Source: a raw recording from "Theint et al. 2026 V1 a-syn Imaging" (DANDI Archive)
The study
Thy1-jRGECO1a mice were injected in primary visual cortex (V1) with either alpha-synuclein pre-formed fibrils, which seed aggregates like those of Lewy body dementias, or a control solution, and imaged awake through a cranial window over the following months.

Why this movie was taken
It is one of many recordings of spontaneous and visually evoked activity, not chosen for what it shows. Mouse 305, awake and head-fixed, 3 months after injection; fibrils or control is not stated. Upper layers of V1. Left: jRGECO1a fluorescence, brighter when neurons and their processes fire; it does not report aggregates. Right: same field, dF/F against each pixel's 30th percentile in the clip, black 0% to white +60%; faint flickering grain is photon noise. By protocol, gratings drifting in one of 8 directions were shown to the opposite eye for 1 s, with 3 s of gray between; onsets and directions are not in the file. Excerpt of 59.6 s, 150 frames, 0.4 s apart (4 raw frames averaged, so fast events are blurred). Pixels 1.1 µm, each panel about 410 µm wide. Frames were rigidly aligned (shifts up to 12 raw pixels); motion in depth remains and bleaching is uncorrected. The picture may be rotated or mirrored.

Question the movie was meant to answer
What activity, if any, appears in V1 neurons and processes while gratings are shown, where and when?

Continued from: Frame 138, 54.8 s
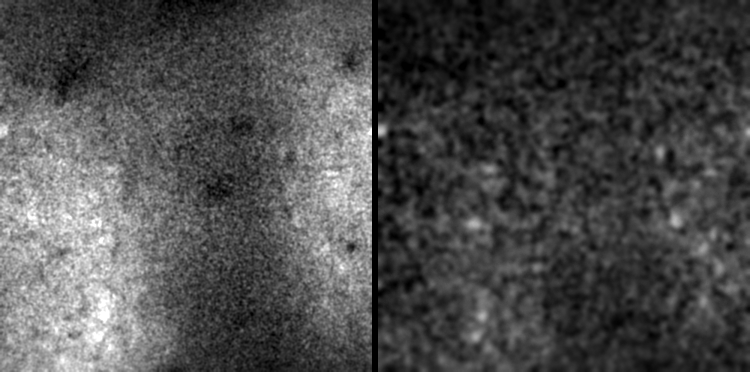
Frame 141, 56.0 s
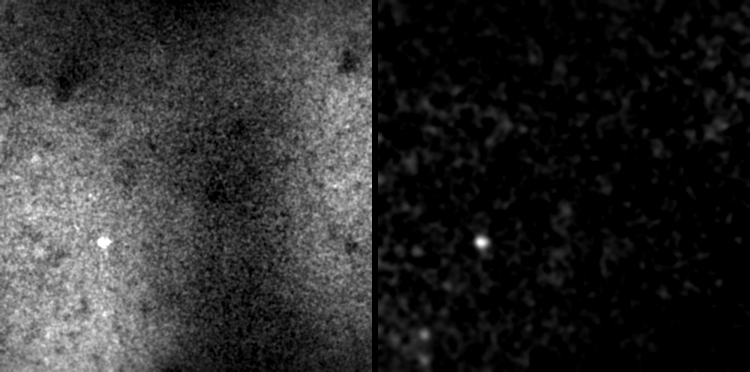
One neuron fires strongly and keeps its calcium high while the network around it winds down. Beside the vessel shadow, a soma-sized element that was indistinct at 54.8 s reaches the top of the scale at 55.2 s, stays there at 55.6 s and is only slightly smaller at 56.0 s, so it is probably a pyramidal neuron spiking throughout. It is the same soma that fired from 7.2, 23.2 and 39.2 s, and at 51.2 s. Four of its bouts now begin 16 s apart, which suggests a stimulus that returns every four cycles, such as one grating axis; its shorter bouts at 42.0 and 51.2 s do not fit. The neighbour bright at 54.8 s, about 20 µm away, is gone by 55.2 s, as are most other elements, which rapid clearance after brief firing can explain.

The neuropil is still raised at 55.2 s, then falls in steps to below baseline almost everywhere by 56.0 s, lowest across the shadow. The vessel gaps stay distinct, so fading input is the likelier cause. Two weak elements near the field's corner appear at 55.6 s and persist; one of these spots was also active alongside this neuron at 7.2–7.6 and 23.2–23.6 s.

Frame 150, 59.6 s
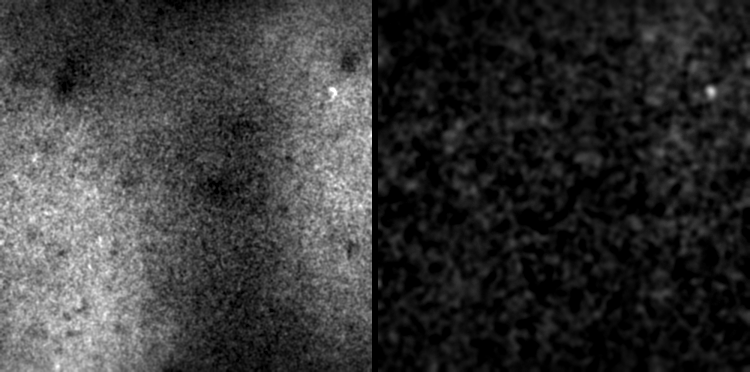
The network closes the clip as it has run throughout, with brief bursts passing between recurring cells over a fluctuating neuropil. The neuron bursting at 56.0 s is still raised at 56.4 s, while the neuropil is far below baseline, weakly at 56.8 s, and near baseline at 57.2 s, yet its compact structure stays visible in the resting fluorescence. Its spiking therefore probably tailed off and calcium was cleared, without loss of focus. Another element on that side, at a site active several times before, is bright at 56.8 s and much weaker at 57.2 s, as the neuropil rises modestly. About 35 µm from the earlier burst, the element that fired at 54.0 s fires again at 57.6 s.

At 58.4 s signal is low almost everywhere. At 58.8–59.2 s the neuropil is raised again, most across the shadow, then falls as a roughly 10 µm element there brightens. Its crescent outline suggests a soma with a dim nucleus, and a weaker signal came from the same spot at 0.0 s.

This last rise follows that of 54.8–55.2 s by about 4 s, with a weaker one at 57.2 s between. The rhythm thus runs to the end of the clip at the stimulus period, though without onsets its visual origin remains an inference.

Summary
Excitatory neurons in upper V1 fire sparsely within a dense neuropil of dendrites and axons. Spiking and synaptic input raise calcium, jRGECO1a brightens, and the signal falls quickly as calcium is cleared, halving within 110–180 ms in Thy1-jRGECO1a mice (PMC6181368). Activity passes between scattered compact elements, probably small somata or thick dendrites, and many are reused. The clearest is one soma beside the vessel shadow, active from 7.2, 23.2, 39.2 and 55.2 s, each time for one to three seconds, and briefly at 42.0 and 51.2 s. One at the shadow margin is active in bouts from 13.2 to 17.2 s. Other strong events come at 11.2–12.0, 34.4, 42.4, 44.0 and 49.6–50.4 s.

The neuropil rises and falls across the field, highest near 7.6, 11.6 and 50.4 s and below baseline at, for example, 12.4, 21.2, 30.8, 40.8, 44.8, 52.8 and 56.4 s. In the dimmest frames fluorescence drops about 10% nearly uniformly, while small vessel gaps keep about 97% of their contrast. Quiet input is therefore a better explanation than lost focus, though some movement or another uniform cause cannot be excluded.

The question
The movie shows sparse, changing elements on both sides of the shadow, plus broad neuropil swings that carry the stimulus period. A 4 s rhythm accounts for about a fifth of the variance of the field's fluorescence, more than in any of 3,000 random traces of matched smoothness. It is absent from this mouse's recording before a black screen and present in two other mice viewing gratings. Much of the neuropil swing is therefore probably grating-driven; visually driven, reliable neuropil responses are known from mouse V1 (PMC5519560).

The pattern of active elements also tends to recur after 16 s, more than when cycles are shuffled (about 0.2% of shuffles). Recurrence at 32 s is stronger still, but a weaker 32 s recurrence also appears before the black screen. If the eight directions came in a fixed order, 16 s would bring back the same axis and 32 s the same direction; that order is a guess. Without onsets and directions, response delay and tuning cannot be measured, and arousal or movement locked to the stimulus remains possible. One clip of unstated treatment cannot show any fibril effect.

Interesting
First, each cycle has a shape: on average the main rise is followed by a field-wide low about a second later and a smaller rise about 2.5 s after the first. This could be a response, suppression or offset, and rebound. I am fairly confident of the shape, not the cause, since equally abrupt falls occur before the black screen without the rhythm. Recording stimulus times, running and pupil with a calcium-insensitive fluorophore would separate these.

Second, the soma that starts bouts 16 s apart may prefer one grating axis. It was picked after the fact and fires off schedule twice, so confidence is moderate; many trials with known directions would test it.

Third, a small bright point in the resting fluorescence beside the shadow stays above its surround throughout, with little change in dF/F. It could be a cell with high resting calcium or jRGECO1a accumulated in lysosomes, known from these indicator mice (PMC6181368). My confidence is low; lysosomal staining and high-resolution stacks could distinguish these.

